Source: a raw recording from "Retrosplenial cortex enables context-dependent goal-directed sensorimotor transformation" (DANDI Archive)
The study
Thirsty head-fixed mice learn to lick for water within 1 s of a 3 ms single-whisker deflection, but only during one of two background noises; licking after a tone is always rewarded. The authors ask how context changes the flow of cortical activity from sensation to movement. In some sessions a blue laser is aimed at one cortical site per trial.

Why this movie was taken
It is one of many sessions, here a calcium-insensitive, light-only control (probably no ChR2). Awake mouse PB197; marker tdTomato (line inferred), so changes reflect blood, movement or stray light, not calcium. One dF/F panel of left dorsal cortex through the skull: anterior right, lateral up, midline along the bottom; top right corner is outside the brain. Black is -2.5%, white +5.2%; pixels 27.8 µm. Four 5 s pink-noise trials (whisker rewarded) are joined, so the picture jumps every 5 s; 0.1 s per frame, 5 raw frames averaged, no haemodynamic or motion correction. Trials: 0 s and 5 s no stimulus, no lick; 10 s whisker, first lick ~10.7 s, water; 15 s whisker, first lick ~15.5 s, water. Laser (timing uncertain): control site just off the left edge, except x 72%, y 31% in the second trial.

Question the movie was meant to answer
Without a calcium signal, does brightness change with laser, whisker deflection or licking, and if so where and when?

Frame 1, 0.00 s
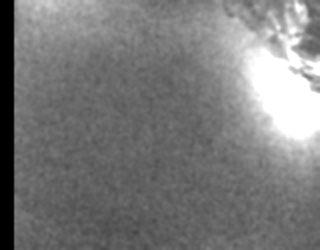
The mouse's left dorsal cortex is seen through the skull, from visual areas at the back through whisker somatosensory cortex to motor and frontal cortex in front. In a trained mouse, a whisker deflection normally reaches barrel cortex via brainstem and thalamus within tens of milliseconds. Activity then spreads to whisker motor and frontal areas, and if the context favours licking, to tongue and jaw motor cortex. Here the cells carry tdTomato, whose fluorescence does not follow calcium, so spikes cannot brighten it directly. What remains is haemoglobin absorbing light, tissue movement and stray light. In other tdTomato mice in a whisker-lick task, the deflection gave no clear response, though small positive signals appeared at midline and frontal regions [PMC8285666].

At this moment the animal is in a no-stimulus, no-lick trial. Most of the cortex sits near its reference level, with no focus in the barrel field. The frontolateral margin, however, exceeds +5%, with a halo fading into neighbouring cortex and a weaker brightening at the posterolateral border. Each place is measured against the dimmest quarter of its own record, so this says that the frontal margin is often dimmer than now, not that it has just risen. It may be the animal's resting level. Structures beyond the brain edge share the contrast, which points to tissue position or light rather than frontal activity.

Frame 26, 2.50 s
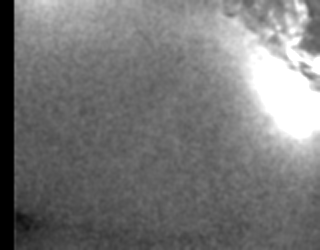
With no whisker input or lick, the cortex shows no sustained sensory or motor sequence. Barrel cortex develops no focus, and no wave travels forward from it. The unstable part is posteromedial cortex beside the midline, probably near retrosplenial cortex and the large venous sinuses. It dips by 0.4 s, is bright at 0.7–1.1 s, loses nearly 4% between 1.1 and 1.2 s, only partly recovers, and is at its darkest around 2.4–2.5 s, with weaker shifts in the same direction across posterior cortex.

Reversals as quick as 0.1 s are too fast for a typical activity-driven blood response, which builds and decays over a second or more. Small brain movements or breathing, either of which can shift blood in and out of large veins, are more likely. Laser spill from the nearby off-edge site could add to the early brightness, but it would not produce repeated dips, and another session of this mouse with known laser times shows no step at this site.

The frontolateral margin stays above the display limit with an almost fixed border, as expected if this is its resting level.

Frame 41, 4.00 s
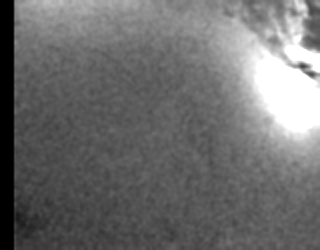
Without whisker input or a lick, barrel cortex still develops no focus and no activity passes forward to motor cortex. The posteromedial cortex keeps fluctuating: its dark patch is nearly gone by 2.8 s, returns within 0.1 s at 3.4 s with a fainter band along the midline, eases through 3.8 s, and dips again at 3.9 s. The band follows the probable course of the midline sinus and changes with the patch, which fits large veins holding more or less blood. The dips recur irregularly, about 0.3–0.8 s apart, so small body movements are as plausible as regular breathing; the heartbeat is too fast to resolve at 0.1 s per frame.

The frontolateral margin stays above the display limit, but its border spreads by about a quarter at 3.7–3.8 s and retreats by 4.0 s while structures at the brain's edge change contrast. Small movements probably ride on the resting level.

Much of the remaining cortex dims with the posteromedial dip at 3.4 s and drifts lower to 3.9 s. The abrupt start points to the same small movement; a slow rise in blood volume or a change in illumination could add the drift.

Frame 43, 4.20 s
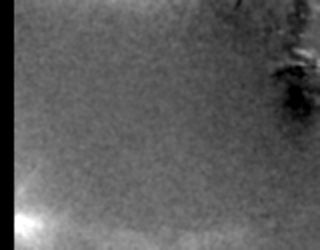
The mouse has most likely moved, shifting its brain or the light reaching it. Within 0.2 s, frontolateral cortex falls from above +5% through a shrunken bright patch at 4.1 s to a core at or below −2.5%, while posteromedial cortex beside the midline goes from dark to strongly bright and a fainter rise appears along the midline.

Opposite changes at the two ends of the cortex, with little change between them, look like a tilt or shift. Detailed structures at the frontal brain edge also change contrast in step. Activity-driven blood flow would not swing this far so quickly, but a brain pressed against the skull could squeeze blood out of the posterior veins and midline sinus at this speed. Laser spill is an unlikely cause: in other sessions the laser lasts only the first second from stimulus time, and this mouse shows large posteromedial rises in a session with no laser.

The frontal brightness can therefore vanish and reverse. Barrel cortex still shows no focus, so large signals at the cortical margins need neither whisker input nor licking.

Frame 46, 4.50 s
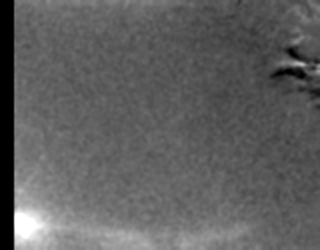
The mouse's probable movement peaks near 4.3 s and largely settles by 4.4 s. The dark frontolateral patch first widens while posteromedial cortex and the midline brighten, along with a fainter rise across posterior cortex. Within the next 0.1 s the frontolateral cortex returns close to baseline, too abruptly for a typical activity-driven blood response. Paired bright and dark edges left at the frontal brain border barely change by 4.5 s, as expected if tissue or overlying structures came to rest slightly displaced.

Posteromedial cortex shrinks back from its peak but stays above the display limit, and the midline band persists along the probable course of the sinus. The band is uniformly bright rather than light on one side and dark on the other, which fits emptier or less absorbing veins better than a sideways shift. Because this brightness outlasts the frontal darkening, the single tilt I proposed earlier cannot be the whole explanation. Barrel cortex still forms no focus.

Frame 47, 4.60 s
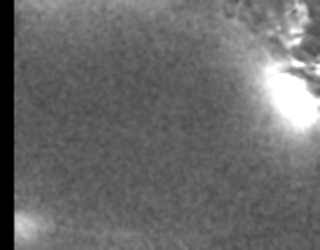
The frontolateral cortex swings back above the display limit within 0.1 s, most likely because the mouse has moved again toward its resting position. My statement that movement had largely settled by 4.4 s was premature: the near-baseline state was a brief pause. The patch fades smoothly into surrounding cortex, as scattered light would, while the detailed structures beyond the brain edge change contrast at the same time. A typical activity-driven blood response could not rise this fast.

The posteromedial cortex dims from its peak and the midline band nearly disappears, again opposite to the frontal change. Veins refilling as the brain settles back would do this, and it revives a tilt or shift as part of the explanation, although the two ends did not stay coupled at 4.4–4.5 s.

Barrel cortex and most central cortex barely change, with no whisker input or lick, so this marginal signal should not be read as frontal motor activity.

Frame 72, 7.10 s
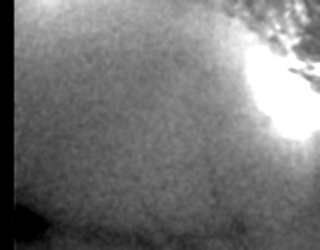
The first trial ends with frontolateral and posteromedial cortex bright together at 4.8–4.9 s, so their opposition is not a fixed rule. The recording then passes into a second trial without whisker input or a lick, so the posteromedial switch from bright to dark at 5.0 s crosses a join and cannot be timed as physiology.

Within this trial posteromedial cortex stays dark. A band along the probable midline sinus darkens further at 5.2 s, together with a thin dark line running into it, probably a bridging vein. All three darkening as one network suggests fuller, more absorbing veins in a quiet animal, held for about two seconds; the resting position of the brain may set that filling.

Frontolateral cortex stays above the display limit, spreading up to 6.7 s and retreating by 7.1 s as the brain-edge structures change contrast, again suggesting movement. The laser now targets cortex just behind this patch, but no local signal appears there at any time in the trial.

Much of central cortex brightens gradually after 5.4 s. Falling blood volume or drifting illumination could cause that. Barrel cortex shows no focus.

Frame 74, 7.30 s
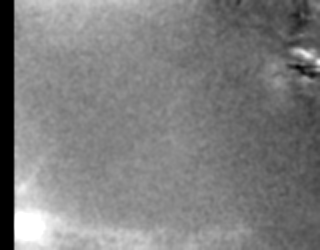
The mouse has most likely moved again, shifting or tilting its brain relative to the light and camera. Frontolateral cortex shrinks from a broad patch above the display limit to a small one at 7.2 s and is near baseline by 7.3 s. Posteromedial cortex passes from dark through near baseline to above the limit, and the band along the probable midline sinus reverses with it. Posterior cortex also brightens faintly while the frontal margin darkens, and paired bright and dark edges sharpen at the frontal brain border, as displaced structures would produce.

This closely resembles the state at 4.4–4.5 s, so the brain may return to a similar position. The laser is now aimed frontally, so spill from the posterior off-edge site is not needed for the posteromedial brightening. The dark line of the probable bridging vein disappears in the same step. Neurally driven blood flow is too slow for that, but movement pressing blood out of surface veins and sinus would be fast enough, so position and venous filling may change together. Barrel cortex shows no focus, and there is no whisker input or lick.

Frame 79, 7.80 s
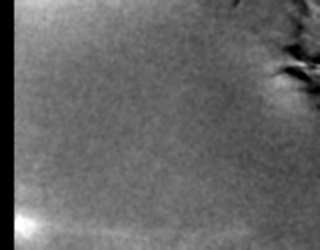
The mouse's brain probably rocks once more relative to the skull or light, then holds a new position at its frontal edge. Posteromedial cortex and the midline band peak at 7.4 s as frontolateral cortex darkens. Frontolateral cortex then climbs above the display limit by 7.7 s while the posteromedial cortex fades, and both reverse by 7.8 s. This repeated opposition supports a tilt over local blood changes, which would not normally swing within 0.1–0.3 s. Breathing or a postural adjustment could drive it, but the movie cannot tell which.

Structures at the frontal border change their light–dark pattern abruptly at 7.5 s and largely keep it, even as neighbouring cortex brightens and dims. A lasting displacement therefore probably underlies the faster rocking, so my suggestion of a return to one similar position was too simple.

Central cortex, including the barrel field, darkens slightly without a focus. Nothing distinct appears at the laser target, with no whisker input or lick.

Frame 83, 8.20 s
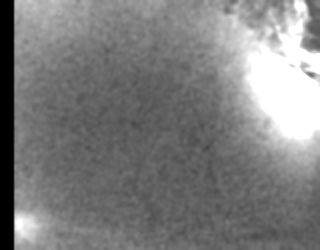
The mouse's brain probably rocks back, bringing the frontal edge out of the displaced position it took at 7.5 s. Frontolateral cortex dips below baseline at 7.9 s while posteromedial cortex and the midline band stay bright, hardly changing. It then recovers at 8.0 s, rises above the display limit at 8.1 s and spreads by 8.2 s, while the posteromedial cortex first dims and the band nearly vanishes. The paired bright and dark edges at the frontal border persist through 8.0 s but are replaced at 8.1 s, so the displacement I called lasting held only about 0.6 s.

Posteromedial cortex stays bright and recovers slightly by 8.2 s despite the frontal spread, so one rigid tilt does not explain everything; local venous filling or uneven lighting may add. The laser target lies in the patch's posterior halo, but no focus centres there. Central cortex, including the barrel field, darkens only faintly, and without whisker input or a lick this frontal surge cannot be read as a motor command.

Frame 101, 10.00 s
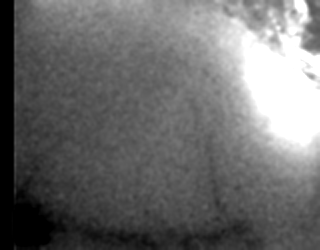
The cortex ends the second trial with abrupt darkening at its posterolateral corner. Within 0.1 s at 8.3 s this region falls from about +2% to −1%; it recovers by 8.5 s, darkens again from 8.7 s, passes the display limit by 8.9–9.0 s and stays dark to 9.9 s. Falls and recoveries of 0.1–0.2 s favour movement or shading at the skull edge over slow vein filling, though the lasting second phase could include blood. Posteromedial cortex stays bright throughout, dipping at 9.1 s, so the two posterior corners behave separately. Frontolateral cortex is bright at the same time, widest at 8.6 s and again near 9.1 s, then retreats. With both ends bright for nearly two seconds, a single front-to-back tilt fails. Central cortex brightens gently after 9.3 s.

At 10.0 s the whisker trial begins, so the darkening of posteromedial cortex and midline crosses the join and cannot be timed. The thin dark line of the probable bridging vein stands out again with the dark sinus, as earlier in this trial, fitting fuller veins. Barrel cortex shows no focus.

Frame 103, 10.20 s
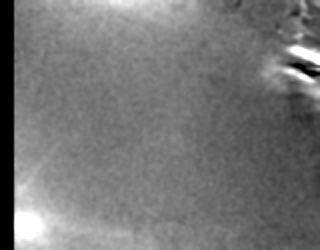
The whisker has just been deflected, and the mouse's brain most likely shifts about half a second before the first lick. Frontolateral cortex loses most of its bright patch by 10.1 s and is near or below baseline by 10.2 s, while posteromedial cortex goes from below the display limit to above it and the dark midline band turns bright. Paired light and dark edges reappear at the frontal border, as displaced structures would produce.

The probable bridging vein loses its dark contrast within 0.1 s, along with the sinus. It had been a single dark line without a bright flank, so blood pressed out of surface veins by the movement fits better than a vein sliding sideways. The lateral border above auditory cortex also brightens by 10.2 s.

Similar swings occurred at 4.2 and 7.3 s without stimulus or lick, so the movement is not unique to whisker trials. Its timing probably is stimulus-linked, however: in four other tdTomato sessions the same collapse followed the whisker or tone by 0.1–0.6 s in eight of nine trials, including one of this mouse with no laser. A startle, whisking or lick preparation could cause it. Barrel cortex shows no focus.

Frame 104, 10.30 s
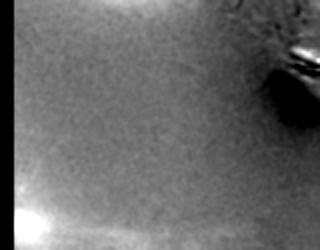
The mouse's brain movement probably continues through its extreme, about 0.4 s before the first lick. Within 0.1 s, frontolateral cortex falls from near baseline to a broad patch below −2.5%, with shading spreading into neighbouring frontal cortex. The paired edges at the frontal border thin and rearrange in step, as shifting structures would. Posteromedial cortex widens only slightly above the display limit, which hides any further rise, and the midline band brightens a little, so the front–back opposition persists but need not be equal at both ends.

The patch's core lies in front of and lateral to tongue and jaw motor cortex, at the brain's margin; that motor area itself dims by only about 0.6%. Even so, the artefact matters, because calcium imaging in a related task reported a real, transient suppression of orofacial cortex after the whisker cue [PMC8285666], which this shading could imitate or enlarge. Here tdTomato cannot report spiking, and activity-driven blood filling would be slower. A similar reversal at 4.2–4.3 s occurred without whisker input or a lick, so startle or lick preparation may contribute but is not required. Barrel cortex still shows no focus.

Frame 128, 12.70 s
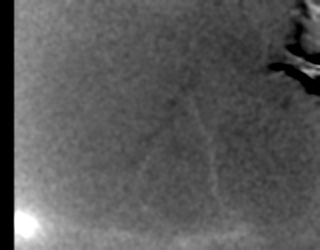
As the mouse licks and drinks, its cortex darkens far more widely and for longer than in the no-lick trials, probably from sustained head and jaw effort moving the brain or shading the light; chewing and licking are among the strongest drivers of brain movement [PMC12119086]. The frontolateral dark patch, present before the first lick, nearly lifts at 10.8–10.9 s, then extends along the lateral border from 11.0 s while posteromedial cortex and the midline band brighten. At 11.3 s the opposition breaks down: the midline dims as darkness reaches over a third of the view, and it holds through 12.2 s. Most of it lifts by 12.4 s.

Central cortex dims slowly from 10.3 s and then drops with the lateral step at 11.3 s, so a rise in blood volume may add to displacement or shading, but the steps are too abrupt for blood alone. By 12.7 s lateral cortex has recovered while central cortex stays about 1% darker than at 10.3 s. The bridging vein, dark at 10.0 s, is now a single bright line in the same place, suggesting less blood or more oxygenated blood in it rather than a sideways shift.

The darkness reaches the barrel field, so the large signals are not confined to the margins. With a calcium indicator, this could pass for lick-related suppression.

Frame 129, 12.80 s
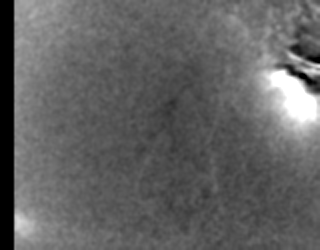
The mouse's brain most likely rocks back about 2 s after the first lick, ending the frontal state that outlasted the broad darkening. Within 0.1 s, frontolateral cortex jumps from near baseline to above the display limit, with a halo reaching into neighbouring lateral cortex, while the dark edge at the frontal border thins. Posteromedial cortex drops from above the limit to only faintly bright and the midline band nearly vanishes. The front–back opposition that broke down during licking is therefore back, in the same form as at 4.6 s without stimulus or lick. A jaw or postural movement could drive it, but individual licks are not marked here.

The bridging vein keeps its bright contrast near the midline through this step, although its lateral end fades. A vein that stays bright while the margins flip suggests a slower change in its blood than in brain position, so venous filling or oxygenation and movement are partly separate. Central cortex, including the probable barrel field, hardly changes, as expected if its mild dimming is a separate, slower blood or lighting effect. The frontal flash cannot be read as motor cortex activation.

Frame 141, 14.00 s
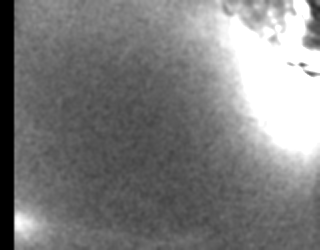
As the drinking mouse passes 2–3 s after its first lick, its brain probably moves in at least two ways, because the front–back opposition I stressed at 12.8 s now comes and goes. At 13.0 s frontolateral and posteromedial cortex brighten together. They oppose each other at 13.2–13.4 s, when the frontal patch first shrinks, then expands as the posteromedial brightness vanishes, and both are bright again at 13.5–13.6 s. The probable midline sinus follows the posteromedial signal, as does, more faintly, the vein draining toward it. Such fast, shared reversals fit movement, jaw effort or breathing pushing blood through these veins better than changing oxygenation.

Frontolateral brightness creeps up from 13.4 s, then gains half its area again within 0.1 s at 14.0 s, reaching along the lateral border to about the extent seen at 8.6–9.1 s without licking. Blood leaving the tissue cannot explain that step, and structures beyond the brain brighten too, favouring stray light or displacement, perhaps from jaw or facial movement. Central cortex, including the probable barrel field, shows only mild shading and no focus.

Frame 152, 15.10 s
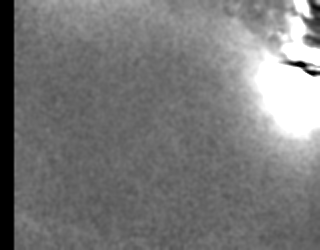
The mouse's brain probably settles into a steadier, displaced position late in the drinking trial. Apart from a brief dip shared by frontolateral and posteromedial cortex at 14.1 s, the two stay bright together from 14.0 to 14.9 s, and the frontal patch holds its size from 14.4 s. The front–back opposition is therefore not a fixed rule, and this state, like the one at 8.2–9.9 s without licking, needs more than a simple tilt.

Central cortex, probably including the barrel field, brightens broadly by nearly 1% between 14.3 and 14.7 s. Because the frontal patch is steady over most of that time, this is probably a separate process: blood volume falling after licking, or a lighting drift. A dark area at the mid-lateral border, glimpsed at 13.6 s, returns from 14.4 s and persists to 14.9 s; local vessel filling or edge shading could explain it.

The next whisker trial starts at 15.0 s, so the smaller frontal patch and dark posteromedial cortex at 15.0 s cannot be timed as physiology. By 15.1 s the posteromedial cortex is already brightening within the new trial. Barrel cortex shows no focus before the lick near 15.5 s.

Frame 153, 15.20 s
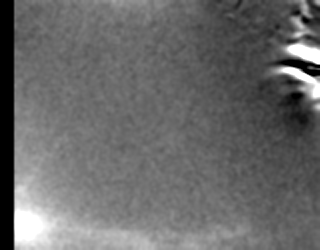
The mouse's brain most likely shifts again about 0.2 s after the whisker trial begins and 0.3 s before the first lick. Within 0.1 s, frontolateral cortex drops from above the display limit to below baseline in small dark patches, while posteromedial cortex climbs above the limit and the probable midline sinus brightens. Paired light and dark edges spread along the frontal border, as displaced structures would produce, while surface veins and sinus may lose blood as the brain moves; activity-driven flow would not change this fast. This mouse shows the same posteromedial rise in a session without the laser, so spill is not needed.

The swing came at the same delay in the previous whisker trial. Two trials alone prove little, but in other tdTomato sessions it followed most whisker and tone stimuli by 0.1–0.6 s, including a whisker trial with no scored lick. It is therefore probably a stimulus-evoked movement, such as startle, whisking or lick preparation, although similar swings also arise spontaneously here. With a calcium indicator, this could pass for pre-lick frontal suppression. Central cortex barely changes, and barrel cortex shows no focus.

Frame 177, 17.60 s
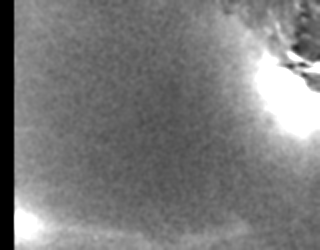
The licking mouse repeats the broad cortical darkening of the previous rewarded trial, so this is probably linked to the response, with effort of the jaw and head moving the brain or shading the light. It need not be licking itself: in another tdTomato mouse a similar darkening followed a whisker stimulus without a scored lick, and in several trials it began before the first recorded lick.

The frontal margin, dark since 15.2 s, brightens for a single frame at 15.6 s and is dark again by 15.7 s, so the pre-lick dip runs on into this darkening. The lateral border follows at 15.9 s, as the midline sinus reaches its brightest. By 16.4 s darkness reaches posterolateral and probably barrel cortex, and the midline has faded. Most lateral cortex recovers within 0.1 s at 16.7 s, too abruptly for blood alone. Fine bright lines, probably vessels, appear with the darkness and fade after it.

Frontolateral darkness re-expands at 17.2 s, jumps above baseline at 17.3 s and passes the display limit by 17.6 s, about 2 s after first lick, as at 12.8 s. Central cortex stays slightly darker than at 15.6 s, leaving room for a slower rise in blood volume.

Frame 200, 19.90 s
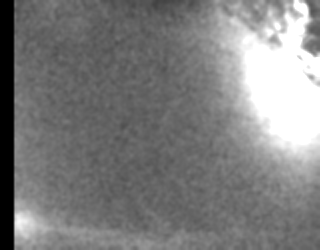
The drinking mouse's brain probably settles back into the displaced posture that ended the previous rewarded trial. Between 18.4 and 19.0 s, about 3 s after the first lick, frontolateral cortex brightens along the lateral border and then largely holds, while structures beyond the brain take on a new, stable pattern. Posteromedial cortex dims at 18.8 s, then stays bright alongside it. The dark mid-lateral area also returns by 19.9 s. This repetition favours a posture adopted after licking, though two trials are few and the two ends were also bright together late in the second, no-lick trial.

Before that, nearly all cortex dims by 18.0 s, including the frontal and posteromedial patches, and much of this reverses by 18.2 s. Such shared, quick dimming suggests reduced light or whole-brain movement more than local blood filling. The posterolateral corner then darkens sharply between 18.2 and 18.5 s and recovers within 0.1–0.2 s, as at 8.3 s without licking, again fitting movement or shading at the skull edge. Central cortex recovers gradually to 19.5 s, as blood clearing after licking could produce, although drifting light would look similar.

Barrel cortex forms no focus, so with tdTomato the large late changes probably reflect movement, lighting and blood rather than spiking.

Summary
In a mouse trained on this task, whisker input normally reaches barrel cortex and then motor areas that drive licking. tdTomato does not follow calcium, so this movie shows only blood, movement and light. The bright frontolateral margin is mostly the resting level, because zero is set by each place's dimmest quarter. Without stimulus or lick (0–10 s), frontolateral and posteromedial cortex repeatedly swung by several percent, often oppositely, within 0.1–0.3 s (4.1–4.6, 7.2–7.8, 8.0–8.2 s). Brain or head movement probably caused this, because brain-edge structures changed in step. The midline sinus and a vein draining into it changed with the posteromedial signal, so movement probably also shifts venous blood. The opposition was not fixed: both ends were bright together at 8.2–9.9 and 14.0–14.9 s.

In both whisker trials the frontal patch collapsed about 0.2 s after trial onset, before the first lick (10.1–10.3, 15.2 s). Darkness then covered lateral cortex (11.0–12.3, 15.9–16.6 s) and lifted abruptly, and the frontal patch returned about 2 s after first lick (12.8, 17.3–17.6 s). Central cortex stayed mildly darker and recovered more slowly, by 14.7 and 19.5 s, perhaps as blood volume fell. Both trials ended with bright margins. Changes at the 5, 10 and 15 s joins cannot be timed.

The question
Largely yes: brightness changes greatly without a calcium signal. The first change in whisker trials is the frontal collapse and posteromedial rise at about 0.2 s. Similar swings at 4.2 and 7.3 s needed no stimulus, but in four other tdTomato sessions the collapse followed eight of nine whisker or tone stimuli by 0.1–0.6 s and none of six no-stimulus trials in their first second, so it is probably a stimulus-evoked movement. Broad lateral darkening followed within 0.4 s of first lick in both rewarded trials and had no equal in the no-lick trials here. Elsewhere it could start before the first recorded lick and once followed a whisker without a scored lick, so licking itself is not required. Barrel cortex formed no focus, in line with other tdTomato mice [PMC8285666]. No local signal appeared at the frontal laser target, and a session of this mouse without laser shows the same posteromedial rise, so the laser is not needed for it. A small laser contribution cannot be excluded, because laser times are unmarked here.

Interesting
1. A thin line draining into the midline sinus was dark at 5.2–6.6 and 10.0 s, lost that contrast within 0.1 s, and was bright at 12.4–13.1 s in the same place. It was a single line each time, without the light–dark pair a sideways shift would leave, and in another session of this mouse it belongs to a branching tree converging on the sinus. It is fairly surely a vein; that movement or effort rapidly empties it is a moderate guess. Imaging at a haemoglobin-isosbestic wavelength with a vessel map and breathing record would test this.

2. Both rewarded trials followed a similar sequence: frontal collapse, lateral darkening, frontal rebound about 2 s after first lick, then bright margins. The response may end in a stereotyped jaw or body posture. Confidence is moderate for the pattern, low for the cause, with two trials. Align many trials to jaw, whisker and body video, including misses and unrewarded licks.

3. Central cortex, probably including barrel cortex, dimmed mildly after licking and recovered over seconds, partly independently of the frontal patch (14.4–14.7 s). This could be a blood-volume response to licking or arousal, or drifting light. Confidence is low. Reflectance imaging with pupil tracking and a lamp monitor would distinguish them.

